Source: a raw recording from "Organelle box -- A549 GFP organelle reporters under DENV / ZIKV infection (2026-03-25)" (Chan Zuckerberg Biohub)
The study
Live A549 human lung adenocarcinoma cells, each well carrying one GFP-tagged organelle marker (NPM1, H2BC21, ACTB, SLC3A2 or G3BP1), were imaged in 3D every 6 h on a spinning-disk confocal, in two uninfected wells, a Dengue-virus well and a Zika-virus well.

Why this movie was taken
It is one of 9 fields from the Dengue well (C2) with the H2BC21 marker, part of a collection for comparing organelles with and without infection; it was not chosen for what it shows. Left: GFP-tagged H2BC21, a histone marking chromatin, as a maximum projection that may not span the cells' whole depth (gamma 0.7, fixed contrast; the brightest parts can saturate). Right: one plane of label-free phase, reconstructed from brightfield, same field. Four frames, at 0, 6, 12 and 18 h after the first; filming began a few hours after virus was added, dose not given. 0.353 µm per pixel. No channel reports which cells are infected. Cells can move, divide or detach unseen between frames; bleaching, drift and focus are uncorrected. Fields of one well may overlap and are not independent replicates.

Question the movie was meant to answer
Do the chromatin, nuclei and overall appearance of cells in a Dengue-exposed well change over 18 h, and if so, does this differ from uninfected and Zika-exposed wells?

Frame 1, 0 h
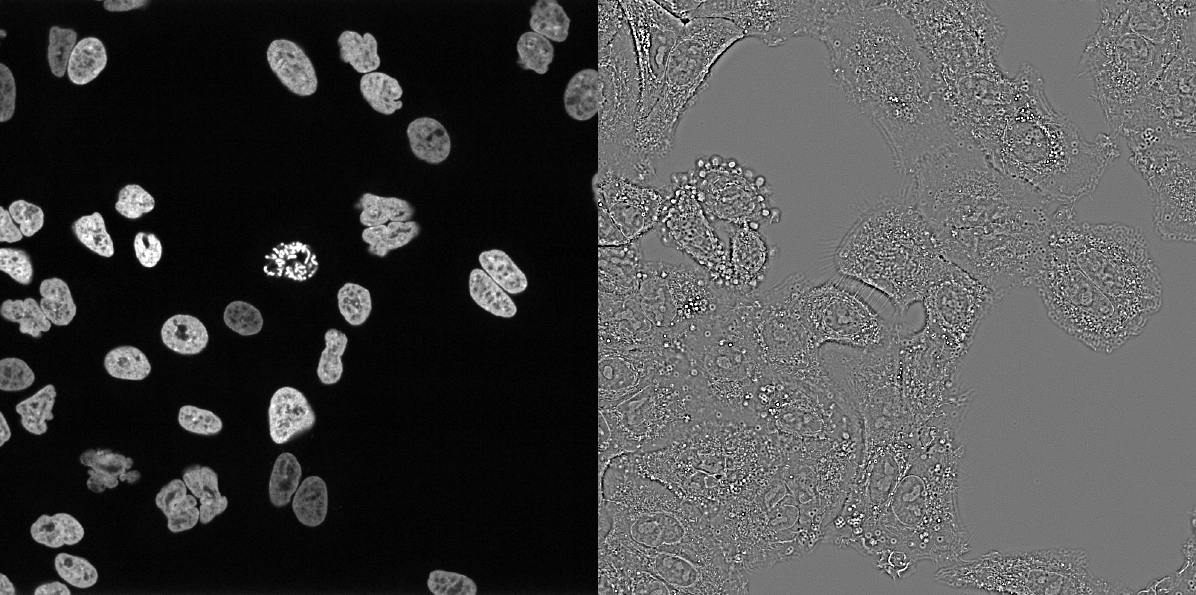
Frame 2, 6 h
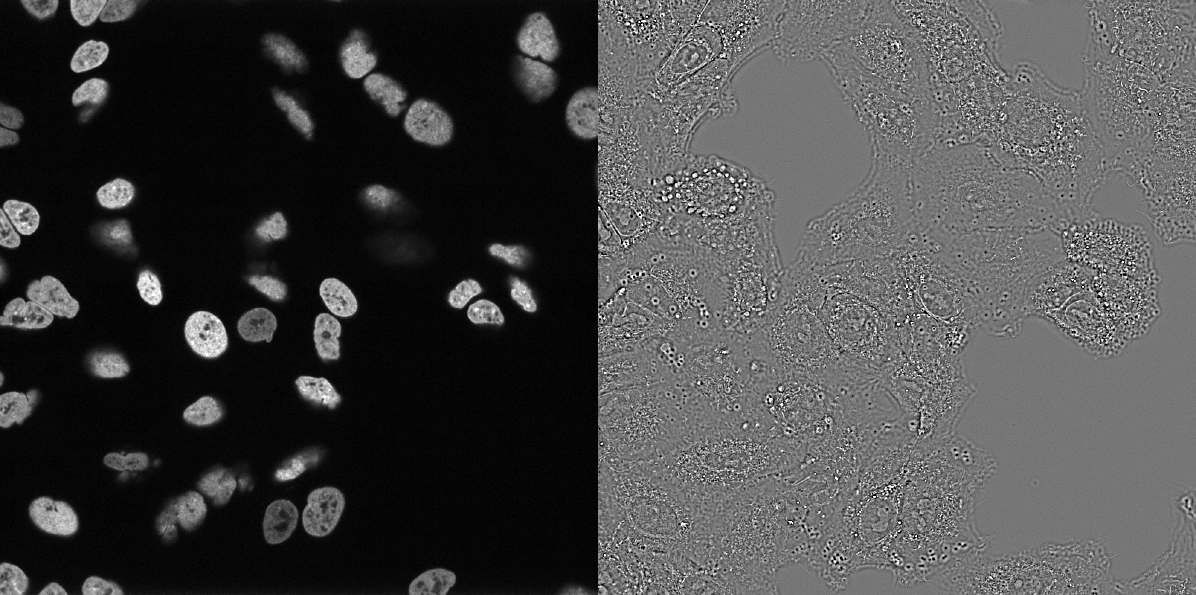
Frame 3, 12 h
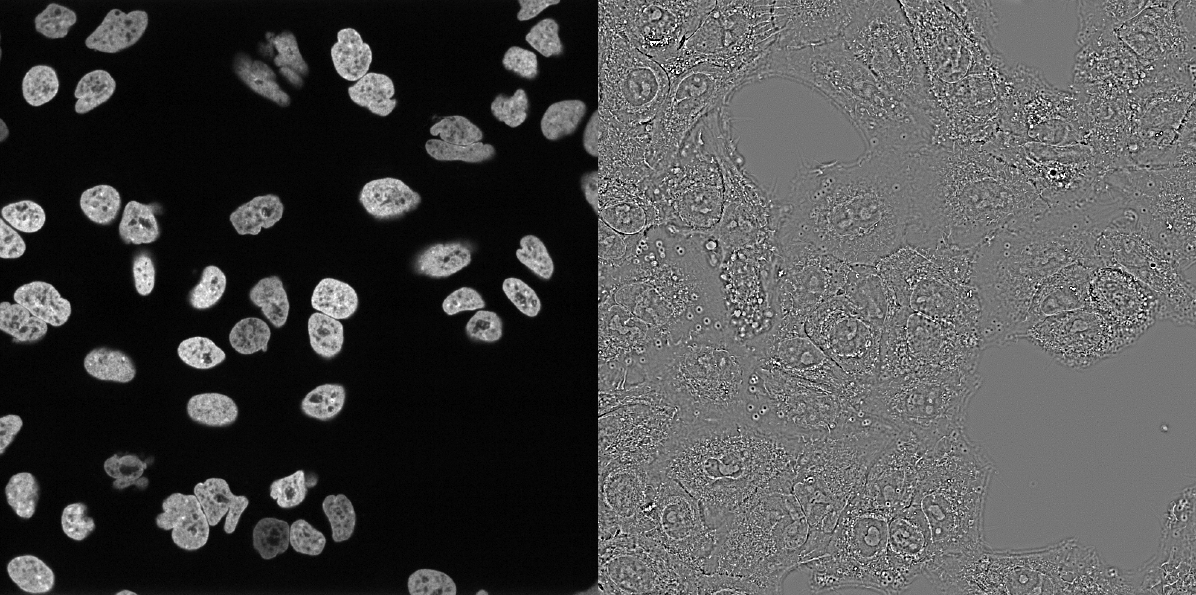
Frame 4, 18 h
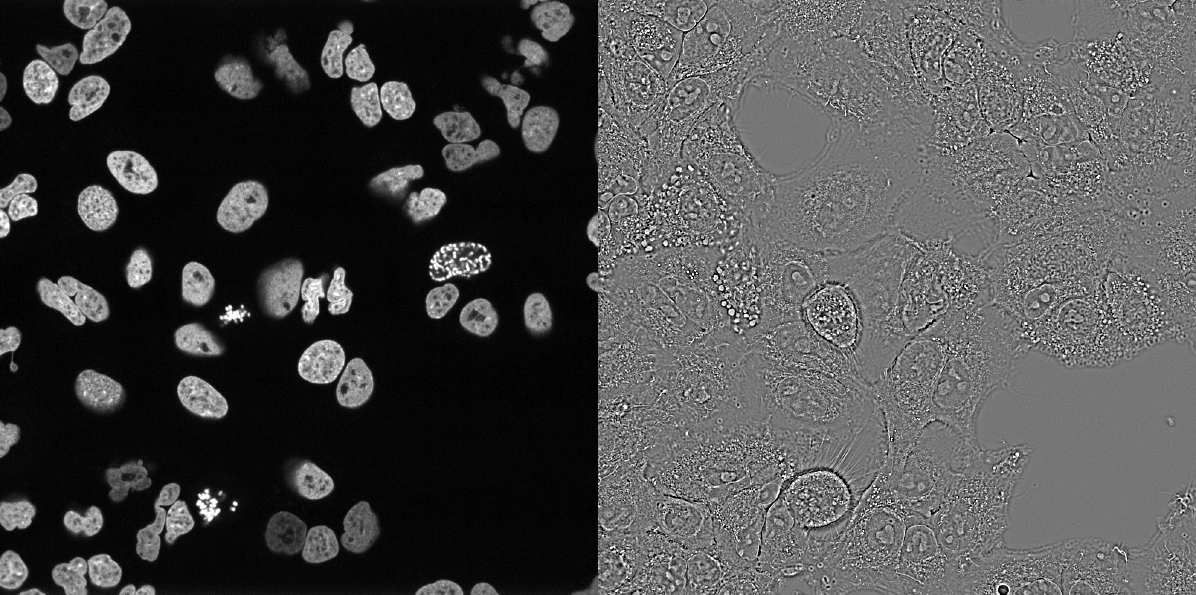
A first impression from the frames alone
The same cells switch in and out of a state packed with round bodies, and one never divides. Frames show the cluster blebbed at 0 h and partly re-spread at 6 h. The narrow cell is packed with round bodies again at 12 and 18 h, and the uppermost is crowded at 6 h, smoother at 12 h and crowded at 18 h. The narrow cell's nucleus stays small, bright and intact while many neighbours divide. Blebs normally retract as cortex reassembles, so recurrence in the same cells suggests a lasting difference: osmotic or contractile stress, vacuolation, or viral effect. Uninfected cells also bleb, so the specificity is open.

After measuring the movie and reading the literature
Two cells bleb, calm down, and bleb again
In a dengue-exposed dish, two of 27 lung-cancer cells followed for 18 hours were covered in small round bodies, lost most of the large ones, and were covered again with intact nuclei; blebbing cells also occur in uninfected dishes, but this full return was seen only here, and its cause is untested.

Limits first: two adjacent cells, one phase plane, four frames, no infection marker. A full return was not found in uninfected wells.

Three A549 cells huddle at a gap edge in the dengue well. At 0 h all are contracted and studded with round bodies, many on the free outline as blebs are. The narrow cell then has 23, 4, 19 and 26 strong bodies at 0, 6, 12 and 18 h, and the uppermost 33, 27, 10 and 37; the third falls from 19 to 1-5. So 2 of 27 fully tracked cells go high-low-high, against 0 of 122 in five other movies, after two granular-texture hits were rejected by eye. The narrow cell's identity is clear. The uppermost could be confused with the third, but distance, chromatin coarseness and a nucleolar void favour the links used.

The 6 h frame is soft and counts fall then in every movie. Matching sharpness leaves both dips, the two cells dip in different frames, and neither nucleus is blurrier in its quiet frame. With a permissive threshold, though, the narrow cell's dip is small (43/33/47/54): it calmed without becoming smooth. A shift of the phase plane relative to the cell remains untested.

The cause cannot be told. Single blebs last about two minutes, so six-hour frames sample a state and recurrence need not mean injury (inference). Nuclei stay intact. The narrow cell's nucleus is small and bright with near-median total GFP, and not dividing is ordinary where nuclei rise only from 43 to 60.

Uninfected wells do contain blebbing: one cell in un2_7 goes from smooth to blebbed (10/5/23/39), and one in un1_6 stays blebbed, though its lobed nucleus may be abnormal. Against a virus-free account, the return was seen only in dengue (2/56 v 0/69 tracks, p=0.20; 4/56, p=0.04, with the rejected hits), and raw body density at 18 h is higher in three exposed fields than in three uninfected ones; the contrast-normalised values overlap. One well per virus cannot settle this.

I favour spontaneous blebbing of poorly spread cells that waxes and wanes over hours (about 60%), with vacuoles (15%) and a viral effect (10%) open. The nearest opened paper shows that cells of one culture differ in bleb competence and that induced blebbing is reversible; vaccinia gives one bleb-and-respread cycle. What is left as new is an 18 h on-off-on record in two cells. The dataset record does not mention it.

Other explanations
Probabilities are for the main cause, with the explanation above at about 60%.
(1) Internal vacuoles or lipid/endosomal bodies at 12-18 h (about 15%). FOR: they overlie the nucleus and fill C. AGAINST: same size range as the marginal bodies at 0 h, some at the rim. Untested without z-stack.
(2) Dengue-driven contraction or vacuolation (about 10%). FOR: return only in a dengue field; counting raw detector hits, 4/56 dengue tracks v 0/69 uninfected (Fisher p=0.04); at 18 h raw body density is higher in three of three virus-exposed fields (1.27, 1.55, 1.35) than in three of three uninfected (1.00, 1.16, 0.96); vaccinia drives a bleb-then-respread cycle (PMC5425256). AGAINST: after rejecting the granular-texture hits it is 2/56 v 0/69 (p=0.20) with adjacent cells; contrast-normalised density overlaps (0.81, 0.65, 0.76 v 0.70, 0.67, 0.52); blebbed at the first frame; uninfected cells bleb; one dengue well.
(3) Phase-plane or focal-height effect (about 8%, higher for C than A). FOR: soft 6 h frame in all movies, threshold-sensitive C dip. AGAINST: spectrum matching, nuclear edge sharpness, A and C dip in different frames.
(4) A/B swap at 12-18 h (about 7% as the main error): removes A's return, leaves C.
(5) Post-mitotic blebbing: possible at 0 h; cannot explain the return without another division.
(6) Early or slow death: nuclei intact, A's grows 1124 to 1585 px; not excluded after 18 h.
(7) Debris: bodies follow each cell's moving outline.

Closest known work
Nearest, PMC10778383 (opened): untreated HT1080 cultures hold 0-5% spontaneously blebbing cells; cells differ in bleb competence, tracking vimentin scarcity at the edge; CK-666-induced blebbing is reversible; daughters bleb while re-spreading. Same: cell-to-cell difference and reversibility. Left as new: an untreated-by-inhibitor A549 cell going on-off-on over 18 h, in 2 cells.
PMC4632591 (passages opened): blebs expand 10-30 s, retract 1-2 min, repeat. Differs: a model of single blebs, minutes.
PMC5425256 (passages opened): vaccinia contracts and blebs HeLa cells, maximal about 3 h 40 min, then they re-spread. Differs: poxvirus F11, one cycle.
Search results only, not opened: PMC4328143 (contractility fluctuations switch zebrafish cells to stable blebs); PMC7508361 and PMC9555206 (Zika cytopathic effects, vacuoles in neural progenitors).

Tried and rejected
Automated search for dip-and-return in 149 full tracks of six movies: finds A and C and two DENV_3 hits that look like granular cytoplasm; the rejection was by eye and unblinded. Cells near the border are excluded, so the un2_7 cell was missed and bleb frequency is not measured. My first draft said body density does not separate wells; that was wrong for raw density at 18 h and is corrected here. A scale-space diameter hit its lower bound and was replaced. un2_8's persistent hit is a granular cell. ZIKV_5's blebbed cells at 18 h are mitotic. Artefacts of presentation: counts come from one phase plane with clipped display contrast (0.4-0.7% of pixels saturated), so bodies out of plane are lost; the GFP projection may omit depth and cannot create phase bodies; the four frames hide everything between them. Folders for two further movies, which I had not opened, were in the sandbox and were not used.

